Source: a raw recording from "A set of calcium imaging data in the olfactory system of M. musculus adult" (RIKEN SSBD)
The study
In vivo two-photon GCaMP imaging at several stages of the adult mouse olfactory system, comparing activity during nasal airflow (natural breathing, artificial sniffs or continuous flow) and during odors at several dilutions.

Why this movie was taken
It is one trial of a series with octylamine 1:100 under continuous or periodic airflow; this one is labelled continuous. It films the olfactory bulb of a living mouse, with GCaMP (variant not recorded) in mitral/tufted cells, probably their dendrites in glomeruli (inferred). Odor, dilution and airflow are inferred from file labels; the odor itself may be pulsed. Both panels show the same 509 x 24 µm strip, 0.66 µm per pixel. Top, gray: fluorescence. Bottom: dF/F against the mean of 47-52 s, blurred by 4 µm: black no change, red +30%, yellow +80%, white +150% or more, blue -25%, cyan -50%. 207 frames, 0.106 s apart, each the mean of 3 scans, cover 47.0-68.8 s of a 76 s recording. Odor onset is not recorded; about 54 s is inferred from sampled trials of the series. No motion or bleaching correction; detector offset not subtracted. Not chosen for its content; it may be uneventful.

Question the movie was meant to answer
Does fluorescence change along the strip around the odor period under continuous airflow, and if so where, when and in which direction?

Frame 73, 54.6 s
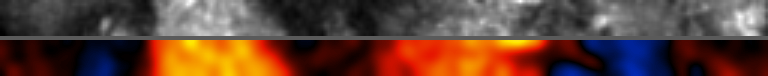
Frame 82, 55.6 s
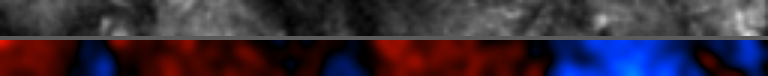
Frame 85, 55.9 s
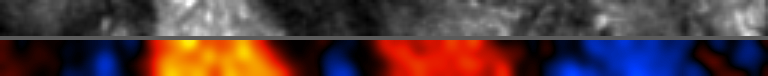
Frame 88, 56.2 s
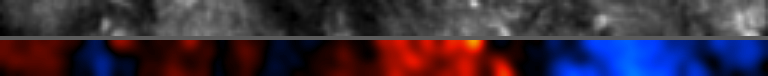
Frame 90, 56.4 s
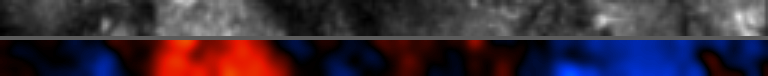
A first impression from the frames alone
One patch is suppressed by odor pulses under steady flow, although the notes report that it is excited under periodic flow. Calcium across this patch falls after odor onset, dips to about -25% just after most pulses of the first glomerulus, and recovers to near baseline within about 0.6 s once pulsing stops (60.4-61.0 s). The earlier notes report that the same patch is excited by pulses in periodic-airflow trials; that comparison is not visible here. A response sign that depends on airflow pattern does not fit fixed lateral inhibition from the first glomerulus. Inference: steady flow may tonically drive this patch through mechanosensitive sensory axons, and odor pulses may reduce that drive or recruit inhibition only when the patch starts active. The sign of a mitral/tufted odor response would then depend on the airflow state.

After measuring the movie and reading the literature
Same glomerulus: odor-suppressed in steady air, excited in sniffs
In one imaged field of a mouse's smell center, one patch of output-neuron signal dimmed when odor arrived in a steady air stream but brightened when the same odor arrived in sniff-like puffs, in two of two recordings of each kind.

What could not be tested comes first. There were no blank pulses, no flow trace, no no-flow trial and no sensory-axon movie, so the cause of the effect is open. A proposed general rule also failed where it could be tested.

The first reader's observation itself is correct. A patch about 53 um wide loses calcium signal when octylamine arrives under steady airflow and gains it under sniff-like airflow. Under steady flow 20 of 20 odor cycles in two trials fall below every pre-odor cycle; under periodic flow 20 of 20 in two trials rise above every pre-odor cycle. Means are -0.18 and -0.19 against +0.17 and +0.12. Dips reach about -0.25 within 0.1-0.3 s of most pulses of the first glomerulus and end by 61.0 s. All six sub-patches agree. Neighbours change in the opposite sign, shifts are about 0.1 pixel, and averaging or blurring cannot make this reversal. The trial is the real unit: two against two, one field.

The mechanism is partly supported. It predicts that steady air keeps the patch active. Gray levels seem scaled per movie, so I used airflow-insensitive pixels as a common scale. In 12 of 12 such mappings the patch sits at 0.66 to 1.70 of the way from its periodic trough to its periodic mean, while the first glomerulus stays near its trough. During odor the patch falls to about its trough level. This fits removal of a tonic drive, but remains inference, because it assumes equal reference baselines.

Several measurements go against a simple story. A neighbouring air-driven region, R, has a similar tone index to the right-edge patch E, yet R rises and E falls, so tone alone does not predict suppression. The patch is already slightly low just before the first glomerulus responds in both steady trials, which would suit a drop in airflow. The first glomerulus's largest or joint largest pulse gives the smallest dip, against inhibition simply proportional to it. My preferred reading, inhibition acting on an already active patch, is about 50% likely; a flow drop about 25%.

The ingredients are known. The nearest paper I opened, Courtiol 2011, shows flow rate reorganizing odor responses in rat and cites continuous mitral firing under continuous air. Basal, partly airflow-driven activity lets glomeruli respond with decreases, and detecting suppression in GCaMP depends on baseline. What remains is one patch whose sign reverses between steady and sniff-like flow. The probable source, Iwata and colleagues 2017, could not be read; the file name suggests these trials are plotted in its Figure 8 or S8.

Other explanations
1. Airflow drops during odor pulses in the steady trials (valve switching), so flow-driven patches dim without inhibition. For: P and E, both air-driven, dim and recover fast; P drifts slightly low before G1 responds, though it is also low at 53.0-53.9 s in one trial's range, so this is weak. Against: R, also air-driven, rises about 0.06; of 358 air-driven columns 126 fall and 149 rise, most of the risers in G1, where odor excitation could mask a drop. Needs blank pulses. About 25%.
2. Fixed lateral inhibition proportional to G1. For: dips lag G1 peaks by 0.1-0.3 s. Against: the first pulse, G1's largest or joint largest, gives the smallest dip; larger G1 pulses do not give deeper dips (r = +0.55 and +0.19 with signed dip, n = 10 pulses each); P's troughs do not deepen under periodic flow. A slow build-up of inhibition could still explain the first pulse. As sole cause about 10%.
3. Odor inhibits the sensory neurons themselves. For: steady tone would expose it; receptor inhibition by odors is in print (titles cited in PMC7335155). Against: the same odor excites P under periodic flow. About 10%.
4. Motion, focus, bleaching or display artefact: about 3%.
5. A different F0 alone: it rescales dF/F but cannot reverse the change in mean; rejected.

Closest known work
Nearest: PMC3027679 (opened), Courtiol 2011, rat. Nasal flow rate reorganizes M/T odor responses, with units classed as excitatory, suppressive or complex at each flow rate; it states that mitral cells adopt continuous firing under continuous nasal airflow (citing earlier work). Left as new: steady against sniff-like flow with a sign reversal seen in one imaged patch.
PMC13116878 (opened): uneven basal glomerular activity, partly airflow-driven, permits graded decreases to odor. Differs: awake, no flow-pattern switch. It summarizes Iwata 2017 as finding airflow-responsive mitral dendrites in 80% of glomeruli.
PMC6597857 (opened): inhalation-linked M/T suppression is rare in GCaMP6f at single inhalations, more common at faster artificial inhalation; its detection depends on baseline activity. Differs: no steady flow in the passages read.
PMC5179112 (opened): respiration gates sensory-evoked M/T firing while odor-evoked inhibition appears throughout the cycle. Differs: optogenetic input, unit recording.
PMC7335155 (opened): odor antagonism in sensory neurons; inhibitory responses easier to detect in glomeruli than in cell bodies.
PMC9145232 (not opened): M/T coupling to odor pulses.

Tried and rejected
Direct raw brightness between movies: rejected, since gray panels appear scaled per movie and G2 and N, which follow the air puffs little, are also 1.3-1.4 times brighter in steady trials. Gray-panel dF/F for amplitudes: rejected, a subtracted display offset exaggerates it. Lateral motion: too small. G1 pulse size as predictor of dip depth: not supported. A general rule 'tonic patch, therefore suppressed': tested on E and R and not supported. Processing: averaging 3 scans (0.106 s) and the 4 um blur cannot reverse the sign over a 53 um patch and 5 s; the 22 s excerpt includes baseline and recovery; projection is not involved (single strip, single plane). The blur mixes signal only near patch edges, and all 6 sub-patches agree.

